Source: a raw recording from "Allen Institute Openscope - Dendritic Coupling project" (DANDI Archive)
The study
Awake head-fixed mice, free to run on a wheel, watch Gabor-patch sequences or natural movies while two depths of a visual cortical area are imaged at once. The project asks whether coupling between apical dendrites and cell bodies depends on how well visual input matches predictions.

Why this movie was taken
It is one of many recordings in the collection, not chosen for what it shows. Male mouse 631188 (Rbp4-Cre;Camk2a-tTA;Ai93, 141 days old), lateromedial visual area; layer 5 pyramidal neurons express GCaMP6f (two-photon, grey, brighter when calcium rises). Left panel: nominal depth 20 µm, aimed at apical dendrites. Right: 300 µm, aimed at cell bodies. A bright cell can ghost at the same spot in the other panel. Blank screen 0 to 9.8 s, then regular Gabor sequences without violations to 44.4 s (four 0.3 s images, 0.3 s blank, repeating every 1.5 s). Recorded running speed is 0 throughout. 160 frames, each averaging 3 raw frames taken at 10.7 Hz (about 0.28 s per frame), so fast events are blurred. Motion-corrected and denoised by the authors; fixed contrast set separately per panel, gamma 0.7; scale not recorded.

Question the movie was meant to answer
What calcium activity appears in each plane during the blank screen and the Gabor sequences, and does it differ between periods or planes?

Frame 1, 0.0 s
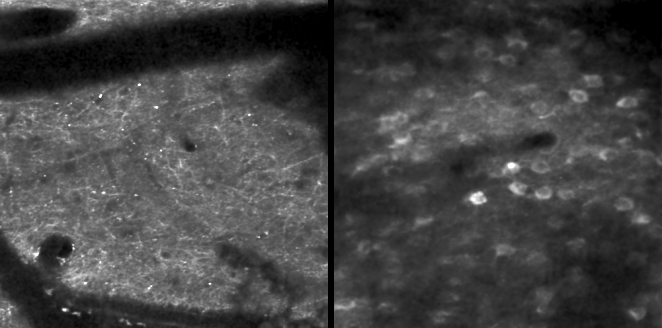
Layer 5 pyramidal neurons link the two planes: each sends an apical dendrite from its deep cell body toward the pia, where it branches into a tuft in layer 1. In work on visual cortex generally, tufts receive much of the feedback from other areas, while basal and perisomatic dendrites collect more local and feedforward input. Back-propagating spikes and dendritic calcium spikes can couple the two compartments, and the experiment asks whether predictable Gabor sequences change that coupling.

GCaMP6f reports calcium entering during spikes and dendritic events. Near the surface it fills a dense mesh of thin processes and bright puncta, probably tuft branches and spines or small cross-sections, though axons of labelled cells could contribute. Pial vessels cut dark bands through the mesh because blood carries no indicator. At depth, many somata appear as rings, as expected when GCaMP stays out of the nucleus; a dark vessel passes among them.

The screen is blank and the mouse is still. Two neurons below that vessel outshine their neighbours, one of them with a very bright spot rather than a ring. They may be firing spontaneously, but strong expression, or indicator in the nucleus, would look the same in one frame. Only a later rise or fall can show activity.

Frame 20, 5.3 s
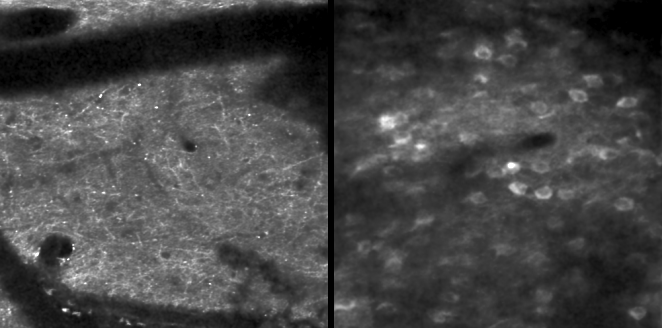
Layer 5 neurons are firing spontaneously: the screen is still blank and the mouse still, yet different cells take turns brightening. The brightest neuron below the vessel at the start falls to a faint ring within about a second, as expected when spiking stops, calcium is cleared and GCaMP6f releases it. Its neighbour with the very bright spot barely changes, which favours strong expression or indicator-filled nucleus over a burst.

In the superficial plane, a forked process, a second process nearby and a few spots at the far edge light up together at 0.6 to 0.8 s and are dark again by 1.1 s. They are probably tuft branches filled by a back-propagating burst or a dendritic calcium event, so such multi-branch events need no visual stimulus. No parent soma can be identified.

Single deep cells and one process flare in turn, one soma at about 4.2 s. By 5.3 s several others on the far side of the vessel brighten close together, and the tuft mesh and the deep neuropil begin a weak, field-wide rise. That points to a brief common input or arousal shift rather than chance overlap of a few cells.

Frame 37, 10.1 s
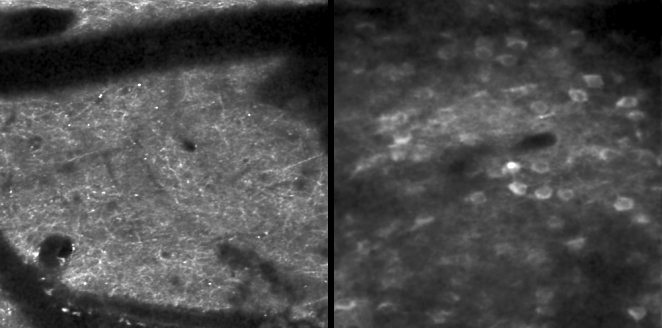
The layer 5 network settles from a shared spontaneous event, then answers the first Gabors. The rise in tuft mesh and deep neuropil that began at 5.3 s peaks at 5.6 s and is over in both planes by 7.0 s, as the active cluster dims to ordinary rings by 6.1 s. Such a joint rise and fall fits a brief common drive, followed by calcium clearance. A ring-shaped neuron below the vessel peaks at 6.4 s and fades by 7.0 s, and another at the far edge peaks at 7.3 s. The very bright spot stays steady, again favouring high baseline fluorescence.

Near the surface, a few puncta beside the looping vessel brighten at 7.0 s and are dim again by 7.8 s, perhaps one short tuft segment or axonal boutons. The mesh creeps up only slightly before the stimulus.

The Gabors begin at 9.8 s, and by 10.1 s both planes brighten across the whole field. The step is steeper than anything in the blank period, and vessel interiors stay dark, which argues against stray screen light. Many labelled processes therefore probably gain calcium together, although one onset cannot separate visual drive from arousal.

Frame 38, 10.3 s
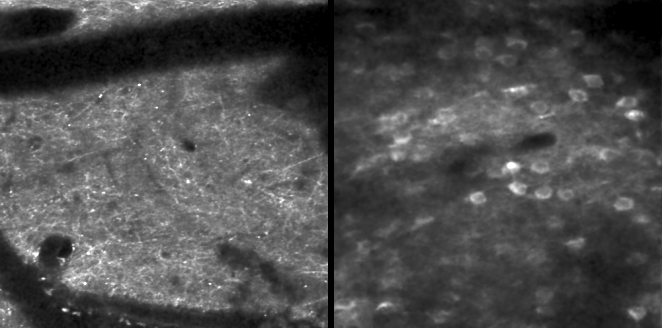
Both layers respond broadly to the first Gabor sequence, about half a second after it begins. Every part of the tuft mesh and of the deep neuropil is brighter than before the stimulus, roughly three times the size of the spontaneous rise near 5.6 s in the mesh. Neuropil pools many dendrites and axons, and in mouse V1 it follows visual stimuli more reliably than single somata do [PMC5519560]. The delay allows for GCaMP6f's rise after the first or second image; an arousal change at stimulus onset could add to it.

On top of this, a scattered subset of somata fires hard. Above the vessel, an elongated soma or thick process brightens sharply after staying dark throughout the blank screen, as does a cell at the far edge; a ring-shaped neuron below the vessel and a few others join. Such selectivity would fit cells tuned to a Gabor's position or orientation, which repetition at the 1.5 s interval would support.

Near the surface, puncta and thin processes stand out above the risen mesh, probably tuft segments. The brightest punctum has no bright soma at the matching deep position, which argues against ghosting. The two planes are co-active, but without traced parent cells this does not show coupling.

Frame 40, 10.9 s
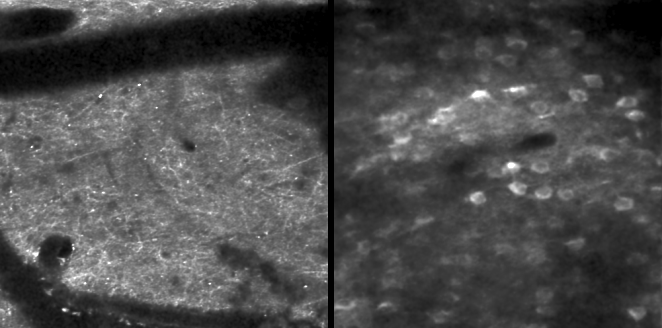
Layer 5 neurons are now being recruited one after another on top of a field-wide response that is slowly waning. Above the vessel, a soma that was barely visible at 10.3 s lights up by 10.6 s and is brighter still at 10.9 s, so it probably kept spiking or fired a burst whose GCaMP6f signal is still building. A neighbouring group on the same side also strengthens. Below the vessel, a ring-shaped neuron peaks at 10.6 s and is already fading, while the far-edge cell active at 10.3 s has dimmed; the elongated soma stays bright.

This staggering would fit cells preferring different images within the four-Gabor sequence, but one pass cannot exclude spontaneous bursts.

Near the surface, several puncta fade after 10.3 s, yet the tuft mesh as a whole, like the deep neuropil, remains well above its blank-screen level at 10.9 s. Layer 1 is therefore still engaged while the somata take turns, probably through many weakly active branches and axons rather than the tufts of the few bright cells.

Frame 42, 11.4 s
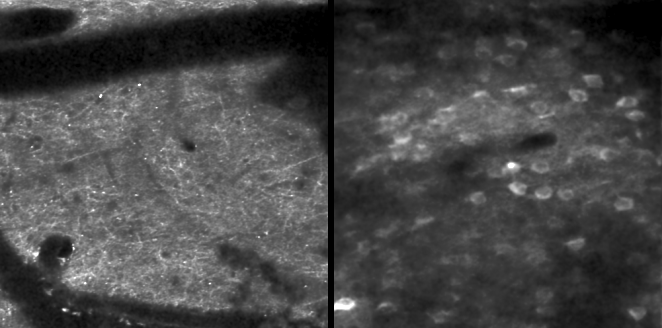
The response to the first Gabor sequence is ending in both layers. Most recruited layer 5 neurons fall quiet: the soma above the vessel drops sharply from its 10.9 s peak by 11.2 s, and the ring-shaped neuron below the vessel returns to near baseline. The neighbouring group above the vessel stays bright until 11.2 s and fades by 11.4 s. The tuft mesh and deep neuropil sink in step, losing most of their rise by 11.4 s.

The 11.0 to 11.3 s blank makes loss of visual drive a plausible cause, with calcium clearance and indicator release setting the pace, although the mesh had begun to wane while Gabors were still on, which would fit adaptation.

One neuron runs against the trend: a cell at the lower margin of the deep plane flares by 11.2 s and is brighter at 11.4 s. It could be a delayed response to the fourth image or a spontaneous burst; it began before the second sequence. It has no clear superficial counterpart. The second sequence has only just begun, too early to judge repetition.

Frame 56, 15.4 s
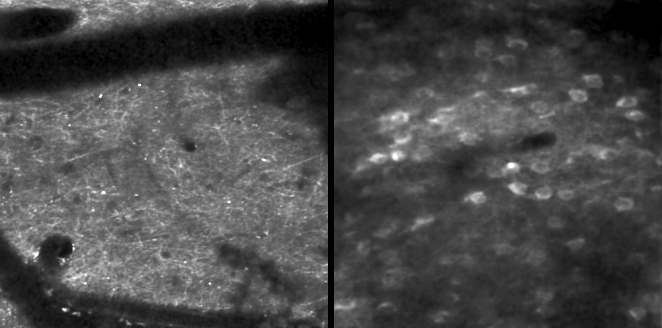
The Gabor response returns in some sequences but not others. Tuft mesh and deep neuropil do not rise with the second sequence, then brighten again across the field at 13.1 to 13.4 s and at 14.8 s, about 0.3 to 0.6 s into the third and fourth, more weakly than at first. The elongated and far-edge cells flare together at 13.4 s, as they did in the first sequence.

Other neurons keep their own time. A round soma on the near side of the vessel rises at 12.0 s, peaks at 12.6 to 12.8 s, partly decays and peaks again at 14.8 s, suggesting two bursts without locking to the 1.5 s cycle. The lower-margin neuron is quiet by 12.0 s and does not refire, which favours a spontaneous burst.

A thin superficial process, probably a tuft branch, brightens beside that round soma's lateral position at 12.6 and 14.8 s, with both bursts. Its linear shape beyond the soma's outline, and its dimness by 13.4 s while the soma is still bright, argue against ghosting. It could belong to that cell, linked by a back-propagating burst or dendritic spike, but the connection is untraced. By 15.4 s a ring-shaped neuron below the vessel and a group above it have brightened.

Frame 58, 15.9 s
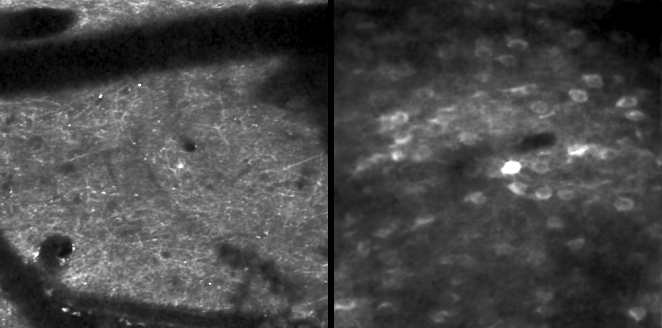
The layer 5 neuron with the very bright spot now fires strongly: its spot grows slightly by 15.6 s, and by 15.9 s the whole soma is saturated, suggesting a spike burst that raised calcium throughout the cell body. High resting fluorescence probably still explains the steady spot, but this cell is clearly not inactive. A soma or thick process beyond the vessel starts to brighten at 15.6 s and flares with it, perhaps through shared input. Both rises appear to start in the blank before the fifth sequence (about 15.8 s), so a response to its first image is a poor explanation; spontaneous firing or a late response remains possible.

Meanwhile, the group above the vessel peaks at 15.6 s and fades, as does the ring-shaped neuron below it, consistent with calcium clearance.

In the superficial plane, a bright spot appears within the outline of the matching position at the same moment. A ghost of the saturated soma is the simplest reading, but the spot is much smaller than the soma and a faint punctum was already there, so a process above the cell is also possible; it is not evidence of tuft coupling. The surrounding mesh dims as the fourth sequence's response wears off.

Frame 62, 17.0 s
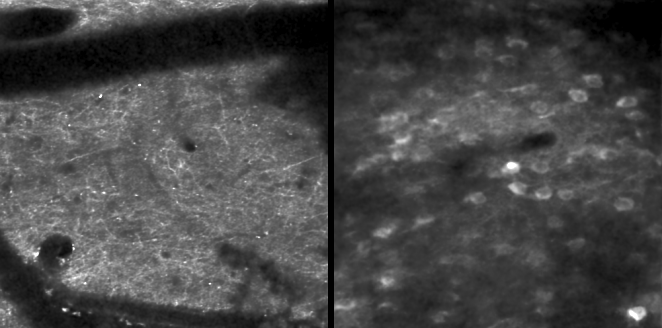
The layer 5 neurons that burst just before the fifth sequence are now recovering at different rates, while other cells take over. The soma or thick process beyond the vessel is much dimmer by 16.2 s and near baseline by 16.5 s. The very bright neuron is still saturated at 16.2 s, then shrinks back toward its usual spot. Its slower return probably reflects a larger calcium load or longer spiking, though saturation stretches the apparent peak. No renewed flare accompanies the four Gabors.

The superficial spot fades with that soma and is nearly gone by 17.0 s, as either a ghost or a process of the same cell would.

A neuron near the far lower edge brightens at 16.2 s, partly dims, then rises again at 17.0 s, suggesting two bursts. Two cells on the opposite side begin to brighten at 16.8 s and are stronger at 17.0 s. They could be responding to later Gabors, but one pass cannot exclude spontaneous firing. The tuft mesh does not rise with this sequence, as with the second, so the population response to the Gabors is unreliable.

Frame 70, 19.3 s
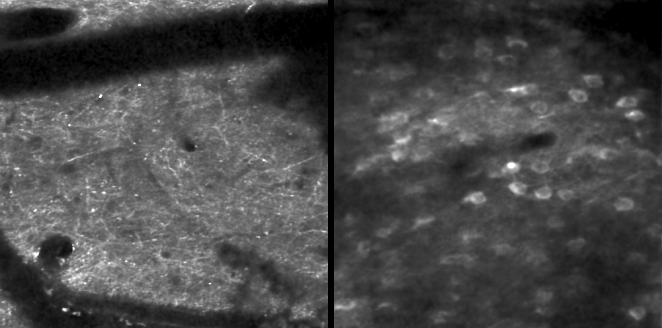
Layer 5 neurons again fire in a selective burst partway through a Gabor sequence, with a field-wide lift behind them. By 17.9 s, about 0.6 s into the sixth sequence, the elongated soma or process above the vessel and a ring-shaped neuron near the far edge flare together, then decay through 19.0 s. The same two cells fired together in the first and third sequences at a similar phase, and neither stirred during the blank screen, which supports a shared visual drive. Their silence in other sequences makes the response unreliable.

Tuft mesh and deep neuropil rise slightly at 17.6 to 17.9 s and more clearly at 19.3 s, 0.5 s into the seventh sequence, so the population response recurs at much the same phase.

The two cells opposite the far lower edge are already dimmer by 17.3 s, while the corner neuron fades later, by 17.9 s, consistent with separate bursts. A thin process beyond the large pial vessel lights up at 17.9 to 18.2 s, dims, and is bright again at 19.3 s. No matching deep soma makes a ghost unlikely. At 19.3 s a neuron below the vessel and a spot above it brighten alongside several thin superficial processes, probably tuft branches or axons with untraced parents.

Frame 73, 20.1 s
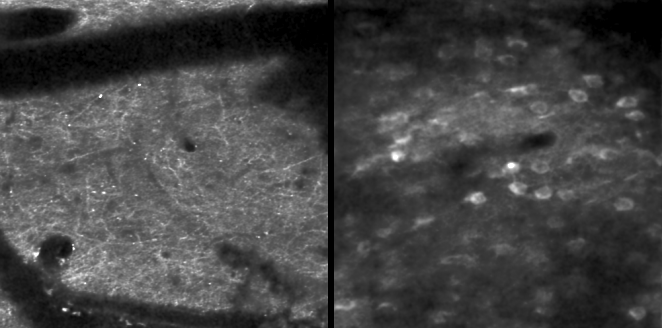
Two layer 5 neurons burst together, and a thin layer 1 process fires with one of them for the third time. By 19.5 s, during the third Gabor, the round soma beside the vessel that fired at 12.6 and 14.8 s saturates, and the neuron below the vessel, already rising, peaks. The elongated and far-edge cells flare in the same frame. The round soma and its companion below the vessel decay by 20.1 s, although the round one is still elevated; the abrupt rise and slower fall fit brief bursts followed by calcium clearance and GCaMP6f release.

In the superficial plane, the straight process beside the round soma's lateral position, the one active at 12.6 and 14.8 s, starts to rise with the soma at 19.3 s, peaks at 19.5 s and fades faster. Its shape argues against a ghost. Three matched events make it a good candidate for this cell's own tuft branch, reached by back-propagating spikes or a dendritic spike, though shared input to two cells is not excluded.

A second process at the far edge flashes at 19.5 s without an obvious matching soma. The rest of the mesh falls from its 19.3 s rise by 20.1 s, as the seventh sequence ends.

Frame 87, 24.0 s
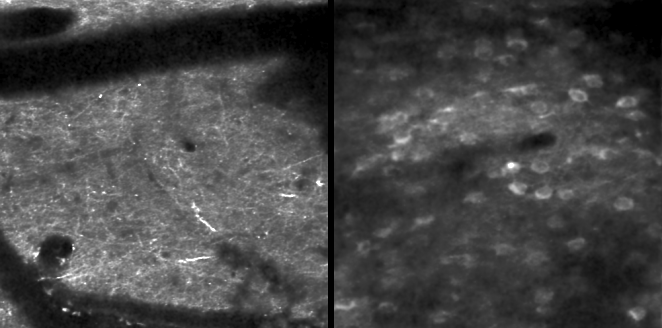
Layer 1 now shows its clearest activity so far: several separate tuft-like segments light up together, beginning at 23.7 s and peaking at 24.0 s. Their closely matched rise suggests branches of one tuft crossing this thin plane, since branches of a single layer 5 tuft in V1 are almost always active together [PMC6974354]; several neurons sharing input, or axons, remain possible. No matching bright somata appear below, arguing against ghosts, and the parent cell may lie outside the deep plane. The onset is about 0.4 s into the tenth sequence, but earlier sequences did not activate these segments.

A smaller group of processes near the lower pial vessel flashed at 21.2 to 21.5 s, without a clear parent.

The somata took separate turns beforehand. A neuron below the vessel, already rising at 20.7 s, is bright at 21.5 s and decays by 23.5 s, while a far-edge cell flares only around 21.5 s. Another soma and its attached process flare at 21.8 s, after the nearby superficial processes had begun to fade, so neither a parent link nor coupling is established. At 22.3 s, 0.5 s into the ninth sequence, the elongated cell flares again with its far-edge partner and another soma above the vessel.

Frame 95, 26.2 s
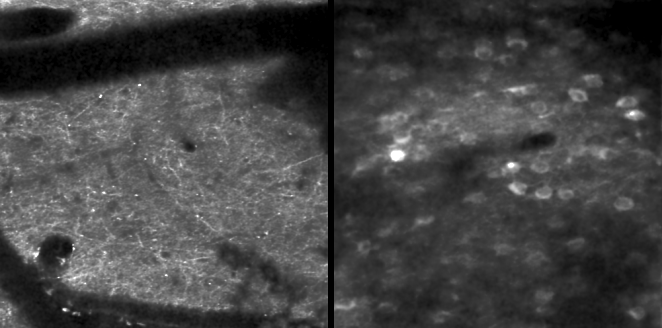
The branches active together at 24.0 s now fall silent together: they are already weaker at 24.3 s and near mesh level by 24.9 s. That shared decline fits one brief event spreading through a single tuft, although separate branches or axons with similar GCaMP6f decay would look the same. The eleventh sequence does not revive them, which argues against a reliable response to its images.

Most layer 5 somata then stay quiet until after 25.4 s. By 26.0 s, late in the eleventh sequence, the round neuron beside the vessel, a ring-shaped cell above it and the far-edge cell have brightened. The round neuron saturates at 26.2 s and the far-edge cell strengthens, so both probably kept spiking or their indicator is still rising, while the ring-shaped cell is already decaying. Onset during the third or fourth Gabor is possible, but so is spontaneous co-firing.

The superficial process that accompanied the round neuron at 12.6, 14.8 and 19.5 s stays dark this time, although the soma is just as bright. If it is this cell's branch, the burst failed to invade it: in V1 about 40% of somatic events in layer 5 fade out before the tuft [PMC6974354]. The silence also shows that the process is not a ghost of the soma.

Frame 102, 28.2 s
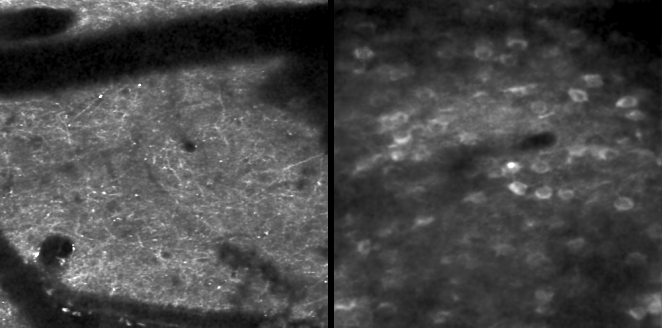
Layer 5 neurons keep handing activity on from cell to cell. The round neuron beside the vessel drops quickly from saturation after 26.2 s and is near baseline by 27.6 s, while the far-edge cell holds until 26.8 s before fading, probably because it spiked longer. The soma on the other side of the vessel that flared at 15.9 s saturates by 27.4 s, late in the twelfth sequence, and is almost back to its resting level by 27.9 s, as expected of a brief burst followed by calcium clearance.

The elongated soma or process above the vessel brightens at 26.8 s, about 0.5 s into the sequence, as in the first, third, sixth and ninth. After its silence during the blank screen, this supports an unreliable response to an early image, present in about half the sequences so far. Tuft mesh and deep neuropil also lift at 26.8 s and again at 28.2 s.

In layer 1, a short process near the lower pial vessel flashes at 26.8 s and is gone by 27.4 s, while several segments of the 24.0 s group glow faintly again. No matching somata light up below them. The saturated neuron has only a faint patch at its matching superficial position, possibly a ghost. By 28.2 s, a far-corner group and a ring-shaped cell at the opposite side are brighter.

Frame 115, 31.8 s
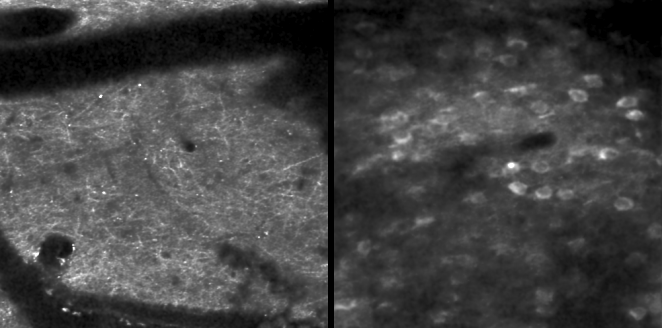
Layer 5 activity pairs with the same layer 1 segments twice. By 28.8 s the elongated soma or process above the vessel and the soma beyond the vessel that burst at 27.4 s flare together, while several separate tuft-like segments light up along a broken line near the surface. Most are dim by 29.3 s, when the soma is only partly decayed. At 31.3 s some of the same segments brighten, more weakly; the elongated cell fires strongly, while the soma beyond the vessel brightens only a little.

No soma brightens beneath these segments, so they are unlikely to be ghosts. They are probably branches of one tuft, and the weaker second event may have carried fewer spikes or failed to reach every branch. The soma beyond the vessel is the better candidate parent because its size of response scales with theirs, but its burst at 27.4 s lit them barely at all, so somatic firing does not always reach the tuft or the match is shared input.

The elongated cell's 31.3 s flare falls about 0.5 s into its sequence, with another lift of both planes, while the 28.8 s flare appears late in its own, so locking is loose. The far-edge cell peaks at 31.6 s with the round neuron and a cell beyond the vessel, all fading by 31.8 s.

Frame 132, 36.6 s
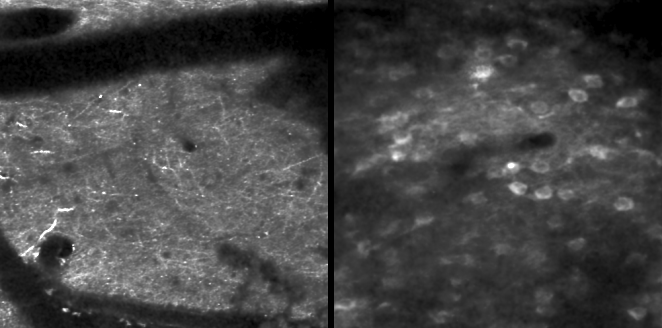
A soma and a set of layer 1 branches fire together twice, weakly and then strongly. At 33.8 to 34.1 s a soma beyond the vessel brightens modestly, with a small process-like spot beside it, while a long branching process beside the looping vessel and several short segments on the same side glow faintly; all fade by 34.9 s. The same branches and the same soma rise again at 36.3 s and are intensely bright by 36.6 s.

This graded, repeated match makes that soma a good candidate parent, with the branches as pieces of its tuft filled by back-propagating bursts or dendritic spikes. Their branching shapes and their distance from the soma's matching position exclude a simple ghost. Shared input to two cells, or a parent outside the plane, remains possible. The elongated cell is dim, so it is not a source.

Otherwise layer 5 was mostly quiet: one lower soma flared at 32.7 s and decayed by 34.1 s, and a corner cell rose briefly at 35.7 s. The tuft mesh and deep neuropil reach their lowest level since the Gabors began, near 34.4 s. The strong event starts around the fourth Gabor of the eighteenth sequence and the weak one at the start of the seventeenth, so neither is locked to one image.

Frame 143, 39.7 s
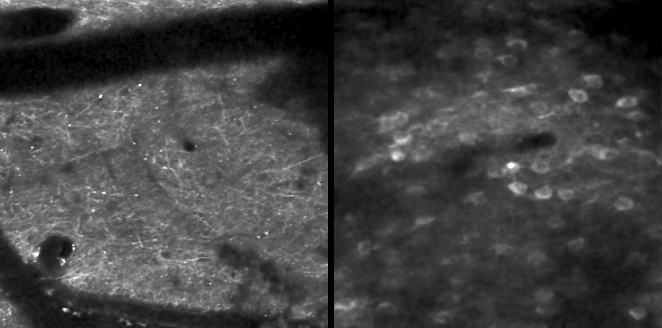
The strong layer 1 event ends quickly: its branches have lost most of their brightness by 37.1 s and are at mesh level by 37.7 s. The soma that flared with them beyond the vessel fades more slowly, still bright at 37.1 s and near baseline by 38.0 s. Thin processes clear calcium faster than somata because of their high surface-to-volume ratio, so the mismatch does not weaken the case for a shared parent made by their two matched rises. The nineteenth sequence does not revive the branches.

Two layer 5 cells then take over. The round neuron beside the vessel, which also brightened at 36.9 s, saturates by 38.3 s and decays through 39.7 s, consistent with one short burst. The superficial process that has fired with it stays dark, as at 26.2 s, so this burst too failed to reach that branch, if the branch is its own. The elongated soma or process begins rising by 38.5 s, is brighter at 39.1 s and stays bright at 39.7 s, suggesting prolonged spiking. Its onset, no later than 0.2 s into the twentieth sequence, is earlier than before, loosening the case for image tuning.

The elongated cell's activity brings no clear tuft event, so its pairing with the layer 1 segments is inconsistent.

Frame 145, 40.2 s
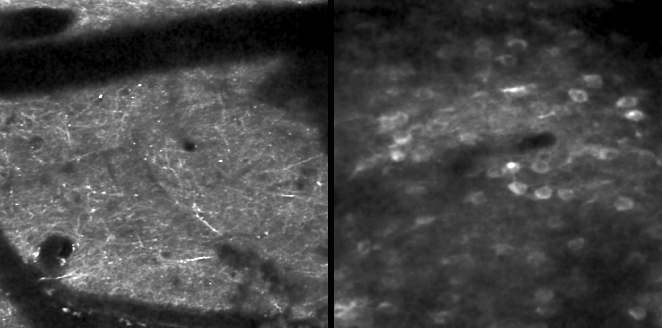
Layer 5 and layer 1 fire together again, and the tuft-like branches of 24.0 s return. The elongated soma dims slightly at 39.9 s, then flares by 40.2 s, so this looks like a second burst rather than simply the prolonged spiking suggested earlier. A far-edge soma flares in the same step, and near the surface several separate segments light up: a diagonal line, a straight process beyond it and one beside the lower pial vessel.

These are the same segments that fired together at 24.0 s, not those of 28.8 and 31.3 s, and their joint return strengthens the reading of one tuft. No somata brighten beneath them, so ghosting is unlikely. The elongated cell was not bright when they fired at 24.0 s, so it is a weak candidate parent; shared input or a parent outside the plane fits as well.

The flare falls about 0.4 s into the twenty-first sequence, near the second Gabor, and both the tuft mesh and the deep neuropil rise across the field with it. The elongated cell and its far-edge partner also fired together at about this phase in the first, third, sixth, ninth and fifteenth sequences, supporting a selective but unreliable visual response.

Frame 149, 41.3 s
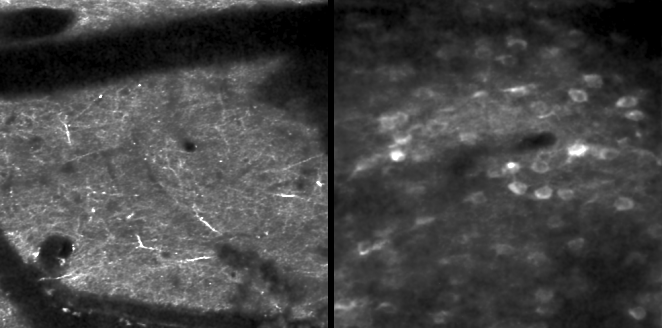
Two groups of layer 1 branches, each seen before, now fire in succession. The first, the 24.0 s group, already bright at 40.2 s, strengthens through 40.5 to 40.8 s and has only partly faded by 41.3 s. It outlasts its earlier event, so its tuft probably had extra calcium entry from a dendritic plateau or further spikes. The elongated cell is already weaker at 40.8 s, which again gives it little claim as parent.

At 41.0 s, around the end of the fourth Gabor, the second group appears: a forked process, a short segment near it and a thin vertical process, all near mesh level at 40.8 s. These include the segments of 28.8 and 31.3 s. The soma near the end of the deep vessel that fired with them then starts brightening in the same frame and saturates by 41.3 s. This third match strengthens that soma as their parent, with back-propagating or dendritic spikes as the link, although its earlier burst at 27.4 s hardly reached them and no branch has been traced. No somata lie beneath the branches, so ghosting is unlikely.

Other layer 5 cells take brief turns: one above the vessel flares at 40.5 s, a spot beside the elongated cell at 40.8 s, the round neuron and a deep process by 41.3 s, and the far-edge soma fades.

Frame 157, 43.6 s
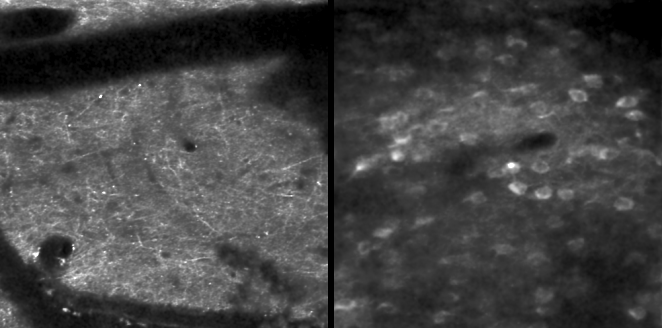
Most layer 1 branches fall quiet while layer 5 cells keep taking turns. The second branch group, bright at 41.3 s, is mostly gone by 41.6 s; the first drops to a faint glow by 41.6 s that lingers through 43.6 s. One straight process flashes at 41.6 to 41.9 s. It is the process seen at 12.6, 14.8 and 19.5 s beside the lateral position of the round soma, which had begun to brighten a frame earlier and now saturates. Its line shape and rapid dimming by 42.2 s, while that soma stays bright, argue against a ghost. All four clear flashes of this process came with bursts of that soma, whereas some bursts left it dark, as expected if somatic spikes invade a tuft branch only at times. The link remains untraced.

The soma at the vessel's end decays quickly by 41.6 s, whereas the round one holds through 42.2 s, suggesting longer spiking. At 42.2 s, around the fourth Gabor, the first one's neighbour and the far-edge cell flare briefly; by 42.7 s two cells on the opposite side peak, then fade. The elongated cell mostly declines through this twenty-second sequence, with only a small bump at 42.2 s, yet the tuft mesh and deep neuropil lift again at 41.9 s, so the population response does not depend on it.

